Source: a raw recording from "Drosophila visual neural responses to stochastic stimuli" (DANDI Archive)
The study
The authors image neurons of the motion-detection circuit in the optic lobe of living fruit flies by two-photon microscopy while the flies view visual stimuli. They alter ion channel expression in single cell types to ask how the timing of excitatory and inhibitory inputs bears on the speed tuning of motion detection.

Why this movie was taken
It is one of many recordings of the circuit's cell types, in control and manipulated flies. This is a female control fly with no manipulation listed (Tm3_GC6f). Tm3 neurons, excitatory medulla inputs to the direction-selective T4 cells, carry GCaMP6f, which brightens as calcium rises. One grey panel shows fluorescence. The clip runs from 0 to 59.69 s in 195 frames, about 0.31 s apart, each the average of 4 raw frames, so faster changes are blurred. Times assume 13 Hz imaging; the file's series header says 3 Hz, taken to be an error. It is an excerpt (raw frames 5373-6152 of 10105), and the stimulus shown during it is not stored. Frames appear already motion-corrected, which can leave black margins and jumps; lightly smoothed, fixed contrast, no bleaching correction. Horizontal stripes or uniform flicker are probably stray stimulus light. Scale and orientation are not recorded.

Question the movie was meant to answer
Does the calcium signal of Tm3 neurons change during a visual stimulus session, and if so, where and when?

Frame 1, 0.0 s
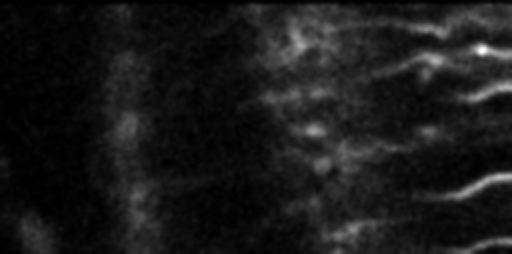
Tm3 neurons carry brightness information through the fly's medulla, and here a row of them is seen side-on in the living optic lobe. From other work, each Tm3 branches in the outer medulla, where lamina neurons such as L1 drive it. It sends a process inward to boutons in layers M9-M10, and its axon continues to the lobula. L1 releases glutamate, which inhibits its targets, so Tm3 depolarizes when light increases. Its own acetylcholine then excites T4 dendrites in M10, which compare this input with differently timed excitation and inhibition to extract direction. GCaMP6f reports the calcium that follows depolarization, and this control fly shows the unmanipulated signal.

Several parallel neurites enter brightly from one side and run into a patchy zone of arbors and varicosities. A dark gap, crossed by at most faint processes, separates these from a dim, continuous band. Probably the neurites and patchy arbors are distal and the band is the M9-M10 terminal layer, although orientation is not recorded. The dim patch beyond the band may be lobula terminals.

The terminal band is dim and the neurites bright, but one frame cannot separate calcium from indicator amount, neurite thickness or focus. This is therefore only the reference against which activity can be judged.

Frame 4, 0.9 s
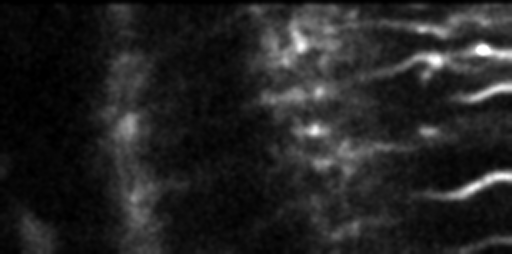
Tm3 calcium probably rises across much of the row, as expected if neighbouring columns are depolarized together by a shared brightening. The neurites dip slightly at first, start to recover by 0.6 s and are clearly stronger at 0.9 s, together with the upper and middle arbors and the terminal band, whose brightest cluster gains about 60%. Stray stimulus light would add as much to the dark gap, which gains only a few grey levels.

The lowest arbor does not join in and is a little dimmer than at the start. Its column may be seeing a different part of the stimulus, or the arbor may have shifted slightly out of the focal plane. A focus change could contribute elsewhere too, because some varicosities also look sharper.

If this is activity, the rise in the band would mean calcium entering the boutons that release acetylcholine onto T4. Arbors and band brighten within the same frames, so this sampling cannot show the signal travelling from one to the other. The dim patch beyond the band gains about a fifth. Without the stimulus record, the trigger remains a guess.

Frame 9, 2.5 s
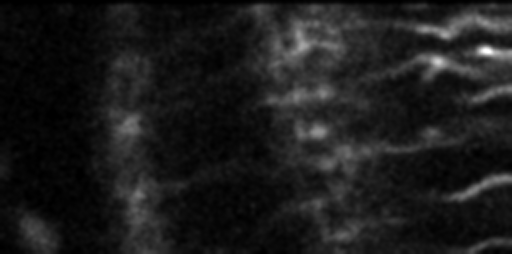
The Tm3 row loses part of the signal it had at 0.9 s, probably through a mixture of falling calcium and tissue moving through the focal plane. The thick entering neurites lose most, about a third or more, and the upper and middle arbors about a quarter: lower at 1.5 s, partly recovered at 1.8 s, then weaker by 2.5 s. The terminal band falls by about a fifth, nearly as much as the arbors, so calcium may be dropping somewhat in the boutons that drive T4 as well. The patch beyond the band keeps its signal.

By 2.5 s different stretches of the cells are in view. One neurite can be followed further below its fading varicosity, the upper arbor has a new outline, and the lowest arbor reappears as its neighbours dim. A faint process also crosses much of the gap from the band, as expected of Tm3 axons linking the two layers.

Focus may therefore have contributed to the earlier rise and to the lowest arbor's absence, but a loss shared by neurites, arbors and boutons still fits a modest calcium decay.

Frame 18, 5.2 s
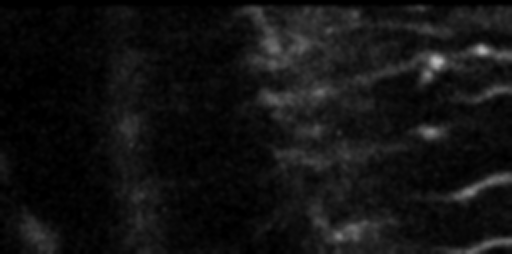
Tm3 calcium probably does rise together across the row here, on better evidence than the first rise gave. After a dip at 3.1 s, the entering neurites, upper and middle arbors and terminal band all brighten by 3.4 s and peak around 3.7 s. Their outlines barely change meanwhile, so focus explains this rise less well than the one at 0.9 s, though the lowest neurite runs opposite, brightening in the dip and dimming afterwards. Calcium entry at the boutons would then favour acetylcholine release onto T4, although the trigger remains unknown.

The fall that follows is larger. From 4.3 to 5.2 s the band loses more than half its signal and most neurites dim, as calcium clearance would produce, and the patch beyond the band falls by about a fifth. But the tissue also moves through the focal plane: a branched varicosity resolves into two spots, an isolated varicosity below it stays brighter than at 2.5 s, and the upper arbor changes outline. The band's loss therefore cannot be taken as an exact measure of falling bouton calcium.

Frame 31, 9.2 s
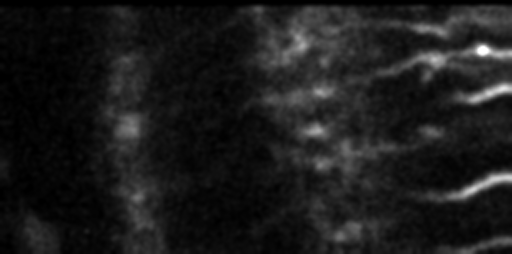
The Tm3 row stays mostly quiet until about 8.6 s, then probably undergoes another shared calcium rise by 9.2 s. The entering neurites brighten strongly along nearly unchanged outlines, together with the main spot of the branched varicosity, the middle arbors and the terminal band, which roughly doubles. The gap stays mostly dark, which argues against stray light. Widespread depolarization, perhaps from a brightening seen by several columns, would produce this pattern. Bright patches appear in the band, probably clusters of boutons where calcium entry would promote acetylcholine release onto T4.

Part of the change is probably focus: the isolated varicosity and the side spot of the branched one fade slightly as their neighbours brighten, and the upper and lowest arbors change shape. The size of the rise therefore cannot be taken as calcium alone. The patch beyond the band, which had kept fading until 8.6 s, brightens slightly by 9.2 s, so the possible lobula terminals may be starting to respond.

A smaller brightening of neurites and arbors near 5.5-5.8 s fades afterwards with little change in the band, too weak to call a response.

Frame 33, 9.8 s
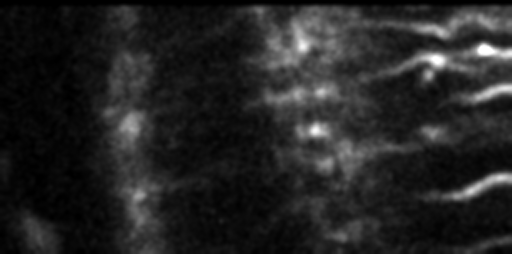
The shared Tm3 calcium rise continues for another 0.6 s in arbors and terminals together. The upper arbor, the middle varicosities, the branched varicosity and the terminal band all brighten stepwise through 9.5 and 9.8 s, each by roughly 35-50%, while the gap stays mostly dark. The matching gain in the band suggests that calcium keeps entering the boutons contacting T4, so acetylcholine release is probably still growing. Two of the thick entering neurites hardly change and a third gains about a fifth, so they have probably nearly levelled off. That difference is too long for electrical spread along a neurite and would suggest continued calcium entry, or different calcium handling, in the synapse-bearing parts.

Focus may contribute: a middle arbor resolves into separate spots, the upper arbor's bright core changes shape, and a faint process appears leading from the band into the gap, probably a Tm3 axon entering the plane. The lowest neurite dims and the lowest arbor does not gain, so the response is not uniform across columns, or that edge is leaving the plane. The patch beyond the band also gains about a third, so possible lobula terminals seem to take part.

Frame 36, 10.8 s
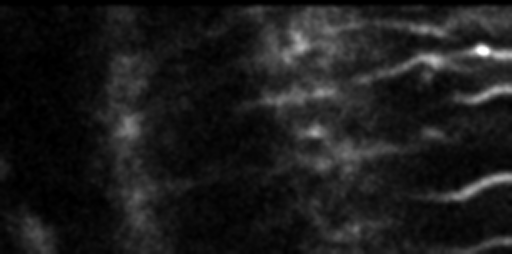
The Tm3 row dips after a short plateau but stays well above its earlier low level, so this is a partial drop and not a return to rest. The arbors, the branched varicosity and the terminal band hold their signal through 10.5 s, then lose about a quarter to a third by 10.8 s. A brief loss of depolarizing drive would do this, since calcium can be pumped out or buffered within about a frame interval, and acetylcholine release onto T4 would then ease as well.

Focus is a strong alternative. The isolated varicosity and the side spot of the branched one, which keep much of their signal when the row is low, now lose more than a third, while the lowest neurite brightens by nearly a third. The upper neurite can also be followed further into its arbor, and a faint process, probably an axon, is visible across more of the gap. The thick entering neurites lose about a tenth to a quarter. The patch beyond the band does not dip, which fits either a shift of the plane elsewhere or a slower signal in the possible lobula terminals.

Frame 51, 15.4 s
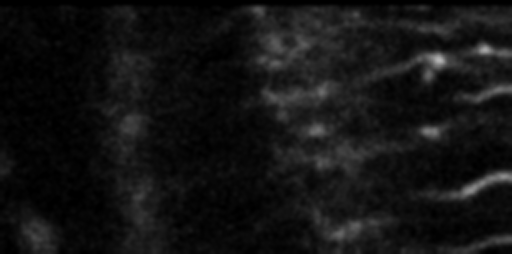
The Tm3 row stays in a fluctuating raised state until about 14.2 s, then falls to a low state, probably as depolarizing drive ends. The arbors, middle varicosities and terminal band recover by 11.1-11.4 s, dip at 12.0 s, peak again at 12.9 s, dip at 13.5 s and recover at 13.8 s. A drive that varies over about a second could produce this, with bouton calcium and acetylcholine release onto T4 following it. But the isolated and branched varicosities dim in the same dips, and in the deepest the lowest neurite brightens, so tissue motion probably shapes them too.

From 14.5 to 15.4 s the arbors, most neurites and the band dim stepwise to about half, as expected when calcium is cleared. This fall comes about 10 s after the one that began near 4.3 s. The upper arbor loses its bright core while the branched and isolated varicosities stand out more, much as at 5.2 s, so a focus shift may add to the depth. The patch beyond the band falls later and by less, a first hint that possible lobula terminals follow the row slowly.

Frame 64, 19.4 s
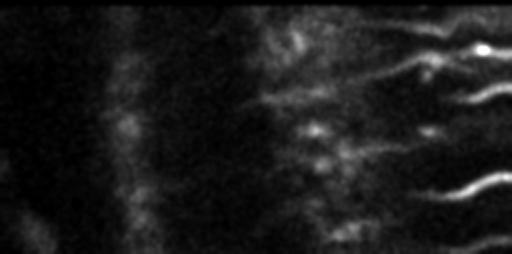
The Tm3 row stays in its low state for about three seconds, with a brief small brightening at 17.5 s, then probably enters another shared calcium rise. The terminal band is faintest between 17.2 and 18.2 s. The entering neurites, middle varicosities and band brighten at 18.8 s and more strongly by 19.4 s, when the upper arbor regains its bright core. The main spot of the branched varicosity joins them. The neurites brighten along nearly unchanged paths and the gap stays mostly dark, so depolarization across several columns fits better than stray light or focus alone. GCaMP6f itself can rise faster than this, so the input probably builds up or repeats over about a second. Clustered patches in the band suggest calcium entering boutons onto T4.

The side spot of the branched varicosity, the isolated varicosity and the lowest neurite hardly share the rise. The first two also stood out in earlier low states, so focus may shift along with the signal, perhaps as the fly moves. This makes the size of each rise less certain. The patch beyond the band has only begun to brighten, well behind the row.

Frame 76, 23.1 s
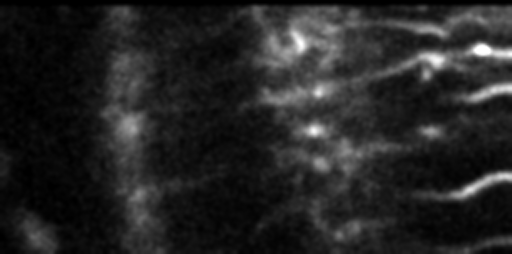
The Tm3 row stays in the raised state that began near 18.8 s, with its signal dipping and rising again instead of holding steady. The upper arbor, the middle varicosities and the terminal band gain signal to 20.3 s, weaken together by about a quarter at 20.9-21.2 s, then recover unevenly to a stronger level by 23.1 s. Two of the three thick entering neurites dip by the same fraction, so the change is not confined to the synapse-bearing parts. A brief loss of depolarizing drive, perhaps from a fluctuating stimulus, followed by renewed calcium entry would produce this in arbors and boutons alike.

The isolated varicosity loses more than a third in the same dip while the lowest neurite brightens, as in the dip at 10.8 s, so tissue motion probably contributes. The upper arbor's core sharpens at 23.1 s, a faint process, probably an axon, extends from the band into the gap, and the lowest arbor dims. The patch beyond the band barely dips and is about a third brighter than at 19.4 s, so the possible lobula terminals seem to follow the row with a delay.

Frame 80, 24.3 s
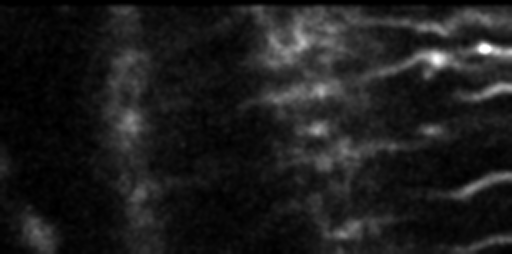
The Tm3 row probably begins to leave its raised state, with calcium falling as depolarizing drive weakens. The upper arbor and middle varicosities flicker but hold much of their signal through 24.0 s, then dim together with the terminal band by 24.3 s. If this is calcium clearance, release onto T4 should be falling too, although the band's brightest bouton cluster still stands out after losing about a quarter.

The thick entering neurites also dim, the lower one clearly by 24.0 s, before most arbors. That neurite also looks thinner, so it may be leaving the plane.

Focus is probably changing: the main spot of the branched varicosity peaks at 24.0 s while its side spot fades. At 24.0 s a faint process runs past the isolated varicosity, which is probably a swelling on a neurite mostly outside the plane. The patch beyond the band reaches its own peak near 24.0 s and has hardly fallen by 24.3 s, so it trails the row.

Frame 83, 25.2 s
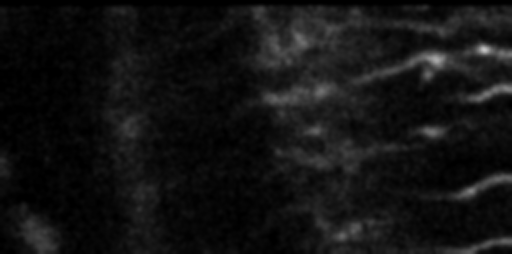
The Tm3 row probably completes its return to the low state, with calcium cleared from arbors and boutons over roughly a second as depolarizing drive is withdrawn. The upper arbor, middle varicosities and terminal band dim stepwise from 24.3 to 25.2 s, the band by about half. The upper arbor's forked core fades in place with its shape largely kept, which favours falling calcium over focus alone. The band's bright bouton cluster now fades too, so release of acetylcholine onto T4 is probably falling.

The isolated varicosity keeps its contrast as its surroundings darken, and a side spot separates on the branched one. Those features also stood out near 5.2 and 15.4 s, so some focus shift may again accompany the fall. These low states, about 10 s apart, with rises near 9 and 19 s, hint at a slowly repeating stimulus, though repeating tissue movement could add to the same rhythm. The patch beyond the band starts to fall too, but by only about a fifth, later and less than the row.

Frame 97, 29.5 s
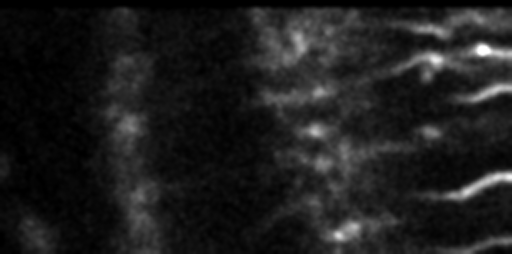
The Tm3 row stays in its low state until about 28.9 s, then probably undergoes a strong shared calcium rise within about 0.6 s. During the low state the neurites, arbors and terminal band fade further, to their faintest near 27-28 s, as expected with little depolarizing drive. By 29.5 s all three brighten together, the band more than doubling, while neurite outlines barely change and the gap gains only about a tenth as many grey levels as the band's main cluster. Depolarization across several columns therefore explains the rise better than stray light or focus alone. Bouton clusters brighten along the band, so acetylcholine release onto T4 is probably increasing.

The lowest arbor and the isolated varicosity now join in, so these parts can apparently take part, and their earlier absences may owe more to focus. The patch beyond the band fades on until about 28.9 s and has begun to brighten by 29.5 s, again trailing the row, as slow calcium in possible lobula terminals might.

Rises near 9, 19 and 29 s strengthen the case for a repeating stimulus of about 10 s, though rhythmic tissue movement is not excluded.

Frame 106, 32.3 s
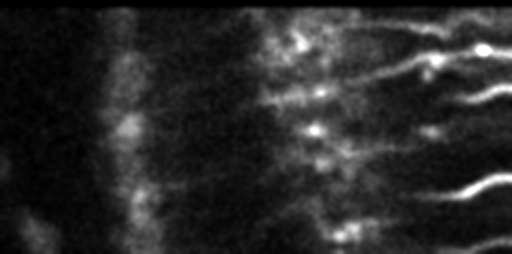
The Tm3 row stays in its raised state, with a shallow dip near 31.1-31.4 s and then a climb to the strongest signal so far. The upper arbor's core and the middle varicosities gain, weaken by about a tenth, then brighten at 32.0 and 32.3 s largely in place, as renewed depolarization would produce. The terminal band's main bouton cluster dips little and ends about two-thirds brighter than at 29.5 s, so acetylcholine release onto T4 probably grows. Two of the thick entering neurites dip more than the arbors and all three climb with them, so neurite calcium probably follows the same course.

Dips came also at 10.8, 12.0, 13.5 and 21.2 s, so the raised state is uneven each time, as a fluctuating stimulus would make it. In this dip the lowest neurite brightens sharply and the lowest arbor returns after fading at 30.5 s, so focus contributes. Faint processes, probably axons, come and go in the gap. The patch beyond the band climbs steadily, by more than a third, and does not dip, so the possible lobula terminals seem to follow the row slowly.

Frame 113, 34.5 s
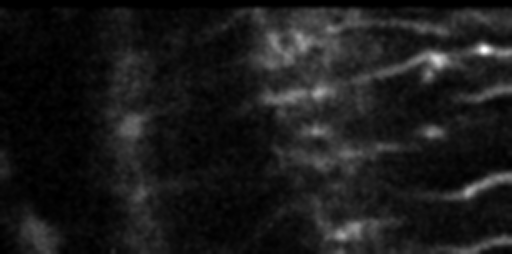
The Tm3 row probably leaves its raised state here, with calcium cleared quickly as depolarizing drive is withdrawn. The upper arbor, middle varicosities and terminal band weaken only modestly until 33.8 s, then drop together at 34.2 and 34.5 s. The thick entering neurites lose about 40-50% over the same two frames along unchanged paths, so calcium probably falls in these neurites as well as in the synapse-bearing parts. The band's bouton clusters fade by about as much, implying less acetylcholine release onto T4.

This fall follows those near 15 and 25 s by about 10 s again, strengthening the case for a repeating stimulus.

Focus may still shift: the upper arbor's bright core opens into a ring-like outline, and the lowest arbor stays distinct at 34.5 s. The isolated varicosity loses much less than the row over the last two frames, and the patch beyond the band only about a tenth, so the loss is not a uniform drop in illumination. The patch again trails the row, as possible lobula terminals with slower calcium would.

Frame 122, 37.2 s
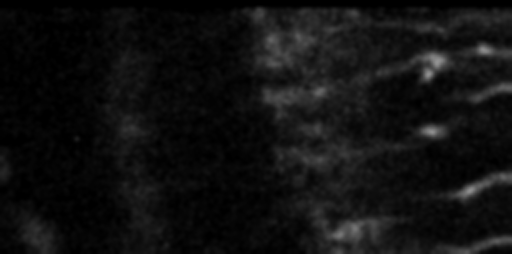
The Tm3 row settles into its low state, probably because depolarizing drive stays weak and the remaining calcium is cleared. The middle varicosities and the neurite feeding them lose most of their signal by 35.4 s, while the terminal band fades more gradually and is barely visible at 37.2 s. Bouton calcium is therefore probably low, with little acetylcholine released onto T4. The upper arbor dims with its ring-like outline still recognizable until 36.9 s, which supports falling calcium over focus alone. This minimum comes about 10 s after those near 17-18 and 27.4 s, again fitting a repeating stimulus.

The middle varicosities brighten at 36.9 s but fade again by the next frame without the band following, too brief to count as a response.

The side spot of the branched varicosity separates, and the isolated varicosity keeps its signal as its surroundings darken, as in earlier low states, so some focus shift is likely. The patch beyond the band falls by more than a third, about a second later than the row. It therefore seems to follow the cycle with a delay, which fits possible lobula terminals taking part with slower calcium.

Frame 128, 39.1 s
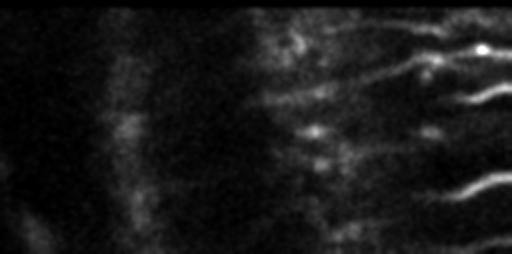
The Tm3 row probably leaves its low state in another shared calcium rise, about 10 s after those near 9, 19 and 29 s, as a repeating depolarizing stimulus would produce. A small brightening at 37.8 s is gone by 38.2 s, too brief to count as the onset. The two thick entering neurites then climb through 38.5 and 38.8 s along unchanged paths, while the middle varicosities stay weak. At 39.1 s the neurites, the middle varicosities, the upper arbor's core and the terminal band all brighten together. The neurites' early lead is too slow for electrical spread, so it may reflect weak early drive or a shift of the focal plane. Bouton clusters reappear in the band, so acetylcholine release onto T4 is probably rising.

The isolated varicosity, the side spot of the branched one and the lowest arbor stand out less than at 37.2 s, so focus may again shift with the rise, whose size stays uncertain. The patch beyond the band has barely begun to brighten, in keeping with its lag behind the row.

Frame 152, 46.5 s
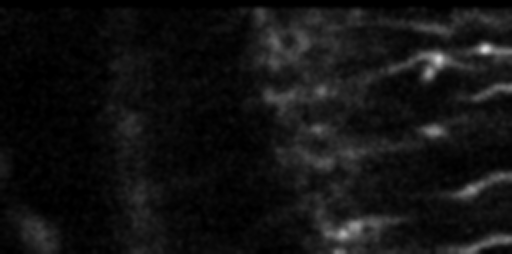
The Tm3 row probably completes another full cycle: a raised state broken by dips, a strongest phase near 43 s, then calcium clearance. The upper arbor, middle varicosities and terminal band are up at 40.3 s, weaken by about a quarter at 41.5 s, peak at 42.8-43.1 s, dip again at 43.4 s and recover by 44.0 s, with outlines largely kept. They then fall steeply, the band to half by 45.2 s. Acetylcholine release onto T4 has therefore probably risen and fallen with the bouton clusters. The whole cycle again comes about 10 s after the last, strengthening the case for a repeating stimulus. The isolated varicosity loses a fifth to a third in both dips, and the lowest neurite brightens sharply in the second, so motion probably contributes to them.

Faint processes, probably Tm3 axons, cross the gap toward the band from 40.3 to 44.0 s and are nearly lost by 45.2 s, as expected if axonal calcium follows the cycle, though focus could do the same.

By 46.5 s the thick neurites have dimmed further, the upper arbor shows its ring-like outline, and the isolated and branched varicosities and lowest arbor stand out, so focus may deepen the fall. The patch beyond the band rises through the raised state and falls by about a fifth with the row.

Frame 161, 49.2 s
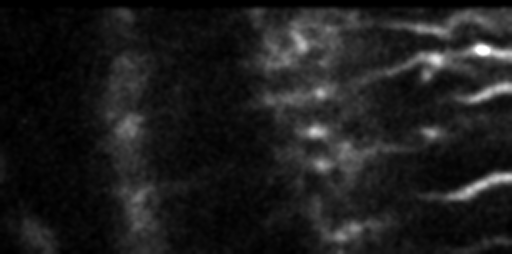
The Tm3 row stays in its low state until about 48.6 s, then probably undergoes another shared calcium rise within about 0.6 s as depolarizing drive returns. Weak brightening at 46.8 s does not last. By 49.2 s the thick entering neurites, upper arbor, middle varicosities and terminal band all brighten, the neurites strongly and along unchanged paths, while the gap stays mostly dark. Bouton clusters reappear in the band, so acetylcholine release onto T4 is probably rising.

This is the fifth such rise at roughly 10 s spacing, which strengthens the case for a repeating stimulus. The thick neurites show no clear lead of the kind seen near 39 s, so that lead is not a consistent part of the response.

The isolated varicosity gains about a quarter, less than the row, and the lowest neurite fades sharply as the upper arbor regains its bright core, so focus may again shift with the rise and exaggerate it. The patch beyond the band reaches its minimum near 48.3-48.6 s and is just turning upward at 49.2 s, again trailing the row as possible lobula terminals with slower calcium might.

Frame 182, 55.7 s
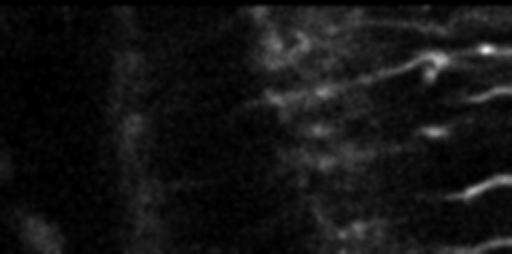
The Tm3 row probably completes its fifth cycle: a raised state broken by dips, a second phase and then calcium clearance. The upper arbor, middle varicosities and terminal band drop briefly at 50.2 s, recover to 51.1 s, lose about a third or more at 51.7-52.0 s, are already recovering at 52.3 s, and are high again by 53.5 s, when the band is at its brightest of the cycle. Acetylcholine release onto T4 is probably highest then. By 54.8 s arbors, band and most neurites have fallen steeply, and by 55.7 s the band is faint, as expected once depolarizing drive ends. This fall again follows its predecessor by about 10 s.

The dips are not uniform: the lowest neurite brightens in both, while the isolated varicosity loses a third or more, so motion probably contributes. As the row falls, the isolated varicosity stands out more, the neurite leading to the upper middle varicosities sharpens and the upper arbor regains its ring-like outline, so focus may shift with the cycle. The patch beyond the band climbs to a peak near 53.2 s and then falls by about a third, so possible lobula terminals seem to follow the cycle, more weakly than the row.

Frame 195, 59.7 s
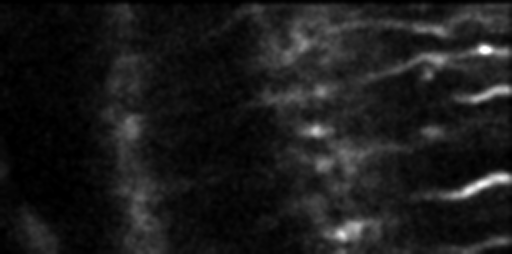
The Tm3 row stays in its low state until about 57.8 s, then probably undergoes a sixth shared calcium rise, about 10 s after the one near 49 s. The neurites, arbors and terminal band are faintest at 57.5-57.8 s, as expected with little depolarizing drive. Neurites and band recover slightly at 58.5 s, and both brighten strongly by 59.1 s along nearly unchanged paths while the gap stays mostly dark. At 59.7 s a middle varicosity and the lowest arbor gain further, and bouton clusters stand out in the band, so acetylcholine release onto T4 is probably rising.

The isolated varicosity and the side spot of the branched one end dimmer than at 55.7 s, and the upper arbor loses its ring-like outline, so focus may still shift with the cycle. The patch beyond the band fades to its minimum near 58.5-58.8 s and then begins to brighten, trailing the row as before.

Overall, Tm3 calcium probably does change, in neurites, medulla arbors and terminals together, at roughly 10 s intervals. A repeating stimulus is the likeliest driver, but without its record that stays unproven, and movement leaves the response size uncertain.

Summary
Tm3 neurons carry brightness increases inward through the fly's medulla. From other work, L1 input drives their outer arbors, and their terminals in M9-M10 release acetylcholine (PMC5435463) that excites T4 cells, which compute motion direction. GCaMP6f here reports calcium, not release itself. The entering neurites, arbors and presumed terminal band repeatedly brighten and dim together, probably because neighbouring columns are depolarized and then lose that drive. After a raised phase peaking near 0.9 and 3.7 s and a fall by 5.2 s, rises begin near 9, 19, 29, 39, 49 and 59 s. The five followed to their end last about 5 s and are uneven, most with one to three brief dips. Calcium then probably clears over about a second, leaving low states near 17-18, 27, 37, 47 and 57 s, when acetylcholine release onto T4 is presumably low. The brightest bouton cluster is about 2.7 times as bright in raised as in low states, arbors and thick neurites about 1.7-2.2 times. Some outlines change with the cycle, so a focus contribution leaves the true response size uncertain.

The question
Yes, probably. Tm3 calcium changes in neurites, medulla arbors and terminals together, about every 10 s. The band and arbors are bright at 9.8 s, falling at 24.3 s, faint at 37.2 s and raised again at 59.7 s. The rises at 28.9-29.5 s and 48.6-49.2 s are the best evidence, because neurites brighten along nearly unchanged paths while the gap gains only about a tenth as many grey levels as the band's main cluster, which argues against stray light. A repeating stimulus, on for about 5 s and off for about 5 s, is the likeliest cause: three other control recordings, two from other flies, alternate with the same period of about 10 s, which independent tissue movement would not produce. The stimulus record is missing, though, so this stays an inference. Motion prevents measuring amplitude exactly, and all times would stretch about fourfold if the 3 Hz header were correct.

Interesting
1. Most raised states contain brief dips, for example at 10.8, 12.0, 13.5, 21.2, 41.5, 43.4, 50.2 and 52.0 s, but the one near 31 s is shallow. Their timing varies between cycles. A fluctuating stimulus could cause them, yet the isolated varicosity usually falls in the same dips and the lowest neurite usually brightens, so tissue motion probably contributes. Confidence in a neural cause is low to moderate. Aligning traces to the stimulus record, with a calcium-insensitive red marker, would test this.

2. The isolated varicosity stands out when the row is low, as at 37.2 s, mainly because its surroundings darken: on average its own signal is nearly the same in both states. It varies most with the brief dips, so it probably reports position as much as calcium. An oppositely responding column is therefore unlikely. Volume imaging would settle this.

3. The patch beyond the band follows the cycle, but about 0.6-0.9 s later and only about 1.3 times brighter when raised. If it holds Tm3 lobula terminals (Tm3 projects to lobula layer Lo4, PMC4496578), their calcium may be slower or weaker than in medulla boutons. The lag is fairly secure; the identity is not. Single-cell labelling and simultaneous imaging of both terminals would test this.

